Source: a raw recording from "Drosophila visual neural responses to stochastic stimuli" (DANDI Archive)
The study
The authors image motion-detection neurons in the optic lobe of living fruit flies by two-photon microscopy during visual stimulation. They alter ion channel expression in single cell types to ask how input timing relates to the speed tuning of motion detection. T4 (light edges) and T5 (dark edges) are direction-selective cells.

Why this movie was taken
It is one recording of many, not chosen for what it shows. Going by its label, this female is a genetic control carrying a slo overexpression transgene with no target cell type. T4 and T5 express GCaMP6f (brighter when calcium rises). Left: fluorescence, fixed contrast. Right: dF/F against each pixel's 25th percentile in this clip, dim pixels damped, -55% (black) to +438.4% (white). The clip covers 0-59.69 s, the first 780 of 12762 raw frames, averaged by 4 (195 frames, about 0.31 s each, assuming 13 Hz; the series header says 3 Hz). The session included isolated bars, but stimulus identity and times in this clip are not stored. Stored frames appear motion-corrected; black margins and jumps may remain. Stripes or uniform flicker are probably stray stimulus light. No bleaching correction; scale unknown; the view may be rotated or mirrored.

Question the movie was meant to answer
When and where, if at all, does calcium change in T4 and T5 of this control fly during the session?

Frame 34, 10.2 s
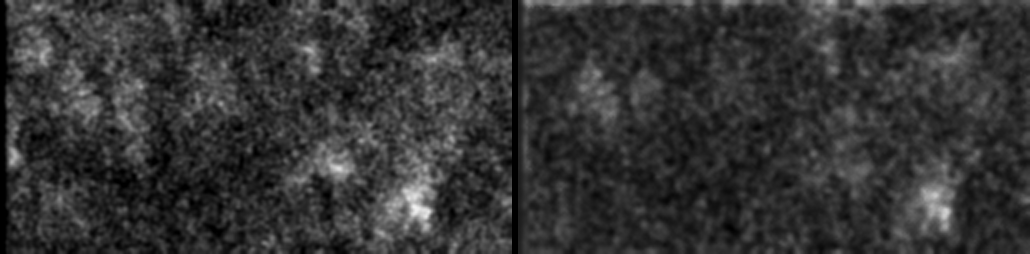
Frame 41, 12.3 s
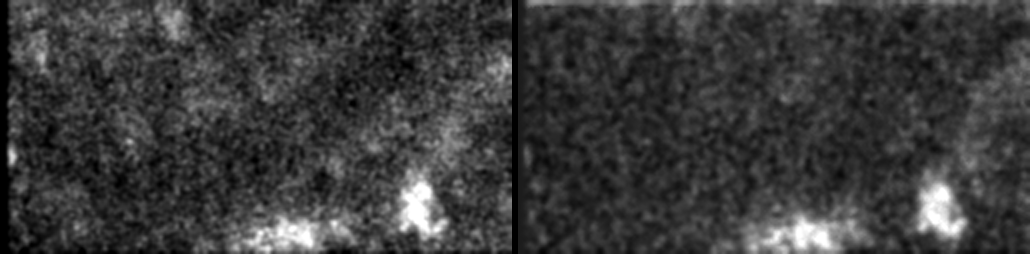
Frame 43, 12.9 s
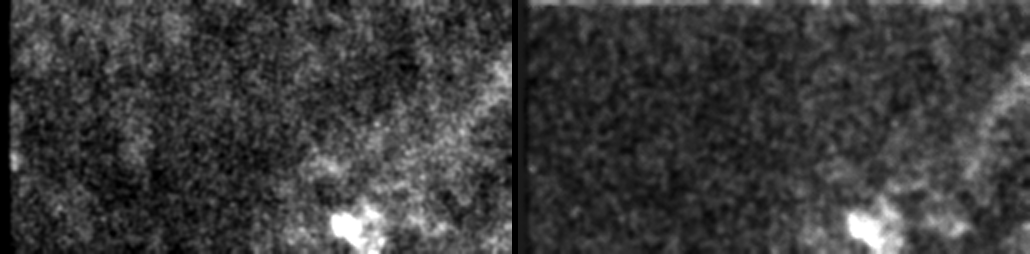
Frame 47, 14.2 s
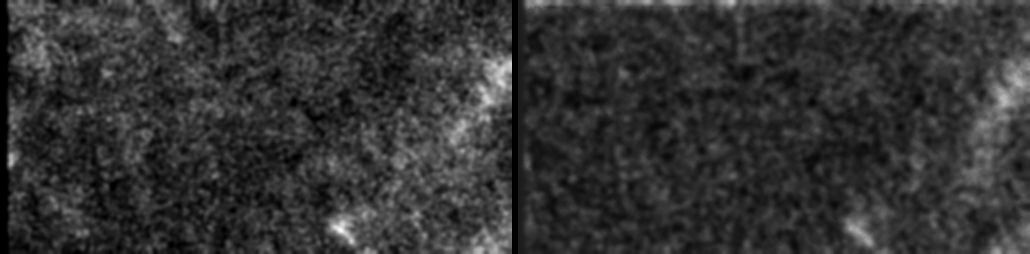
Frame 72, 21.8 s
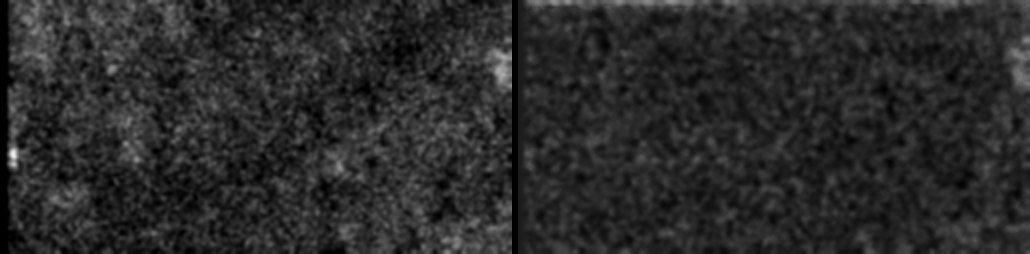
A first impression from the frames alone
The four waves look like two light-then-dark passes of a wide bar, the second pass reversed. The notes record the background rising near 8, 32.5 and 57.8 s, and falling by about 28.6 and 52 s. That gives a background cycle of about 25 s. Each lit period holds two waves in the same order, about 12-13 s apart: near 11-13 and 24 s one way, then near 34 and 46 s the other way. If the background is stray screen light, waves one and three would follow the brightening and waves two and four would lead the darkening. My inference is that the first of each pair is driven by a light edge (T4) and the second by a dark edge (T5). The unlabelled session would then separate the two cell types by time even though both carry the same indicator.

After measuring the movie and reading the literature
Stray light and calcium reveal alternating edge stimuli
In fly recordings with no stored stimulus log, leaked screen light shows the scene slowly brightening and then darkening about every 24.5 seconds; calcium rises during both changes, and in the four recordings where it could be measured a band that looks like the input branches of the light-edge cells responds mainly to brightening.

T4 and T5 are the fly's first direction-selective cells; T4 follows light edges and T5 dark ones. Both carry the same indicator here and the stimulus log is missing. No stimulus record or source Methods could be read, so what follows rests on light and calcium alone, over barely two cycles.

The first reader's background cycle is real. In the main movie dim pixels rise near 8, 32.5 and 57.5 s and fall in between. The step is about 11 units in dim and bright pixels alike in the first lit period, less uniform in the second, as added light would give. Outside tissue in another fly it is a clean trapezoid, with ramps of 4-5 s and a period near 24.5 s. The cycle appears in all five other movies.

Four waves sit inside the ramps, at median 12.0, 24.6, 34.8 and 47.1 s. This corrects the reader, who had two of them lead the darkening. Between 315 and 958 of 1100 sites respond per ramp, against at most 19 in quiet windows. The first pair runs left to right and the second right to left; same-direction waves share sites better than opposite ones. Order and reversal are clear in three of five other movies, weak in one and absent in one. A stricter map-to-map comparison supports only two of five, and some quiet windows also show spatial order, so the order statistic is not proof by itself.

The best test of T4 comes from the other flies. A curved band at the tissue margin is in view in four; in all four it responds far more in light ramps (44-147 units) than in dark ones (0.5-30), and its dark-ramp peaks do not rise above the preceding hold. Against this, one third of the band in other5 nearly matched its weaker light response in one dark ramp (40 vs 48). I infer that the band is the T4 dendrite layer of the medulla; no landmark labels it. No dark-only band was found, so T5 in the dark ramps is by exclusion, and in the main movie both assignments are borrowed.

A single wide bar would have to span more than two screens; separate edges are simpler, but luminance cannot decide.

Averaging cannot make these ramps, but display scaling makes amplitudes approximate and blank registration affects frames 154-155.

None of this is new biology. Sorting T4 from T5 with bright and dark edges is standard, and their dendrite layers have been imaged under one driver. What remains is practical: stray light may restore lost stimulus timing. The stimulus file would settle direction, speed and the third lit period.

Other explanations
1. One very wide light bar. The screen stays fully lit about 8 s between 5 s ramps, so it would span about 2.5 screens (inference). Luminance cannot exclude it; two edge epochs are simpler. 0.15.
2. Full-field dimming and brightening without motion. Against: spatial order and its reversal in main and 3 of 5 others. For: no order in other6, weak in other5, and negative rho in some quiet windows. 0.08.
3. Background is out-of-focus GCaMP. Against: additive over brightness, flat plateau outside tissue with shared timing. For: some sharp bumps do reach those areas (other6 at 12 and 35 s), and the main-movie step in period two is not perfectly uniform. 0.03.
4. Movement or registration artefact. It affects frames 154-155 and much of rec_15982614, but cannot make a light-preferring band in four flies. 0.03.
5. The band's signal is stray light or autofluorescence. Against: it is transient, falls while the screen stays lit, and its peaks exceed the adjacent background step (e.g. 86 vs 9.8 in other4). 0.04.
6. The band is T4 plus something else, or another neuropil edge. No landmark excludes this. 0.1.

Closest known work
Nearest: PMC8769539 (opened by passages): GCaMP6f in T4/T5 terminals, full-contrast dark or bright edges at 20 deg/s across the full screen in four or eight directions, used to sort T4 from T5; terminals retinotopic. Same protocol type, indicator and logic. Different: logged stimuli in pseudo-random order; here the stimulus is deduced from stray light. That deduction is all that is left as new.
PMC13211874 (opened by passages): T4/T5 recordings always started with ON and OFF edges in four directions for ROI selection. Same: edges at session start. Different lab and aims.
PMC5582866 (opened by passages): T4 and T5 direction selectivity measured separately with ON and OFF edges.
PMC10673857 (opened by passages): T4 dendrites imaged in the medulla and T5 dendrites in the lobula under one driver, preferring ON and OFF edges. Same dendrite-layer logic as the band; different indicator and filtered display.
PMC9474608 (source): tried, not available.

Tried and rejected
Fold at 49 s: clip too short. Clean cell-free ROI in the main movie: none, replaced by the additive-step test. Separating T4 from T5 by site in the main movie: polarity maps repeat poorly (r 0.24 main, 0.19 other3; 0.41-0.69 in the rest). Reversal as a universal rule: absent in other6, weak in other5. Dark-only T5 band: none found. Activity at 9-10.5 and 58-59.7 s in the main movie: little left-right order (rho 0.48, 0.18), site maps correlate r 0.67; cause unknown. The other3 ROI at y 5-25 was dropped for registration blanks; blue margins in polarity maps are artefacts.
RAW-DATA PROCESSING. Averaging four frames (0.31 s) limits timing but cannot create ramps of 4-5 s. The dF/F panel was not used for measurements. Fixed contrast with gamma 0.9 and clipping distort amplitudes, so ratios are approximate. Blank registration could bias maps in frames 154-155 and other3. The 60 s excerpt covers barely two cycles, so strict periodicity is untested.

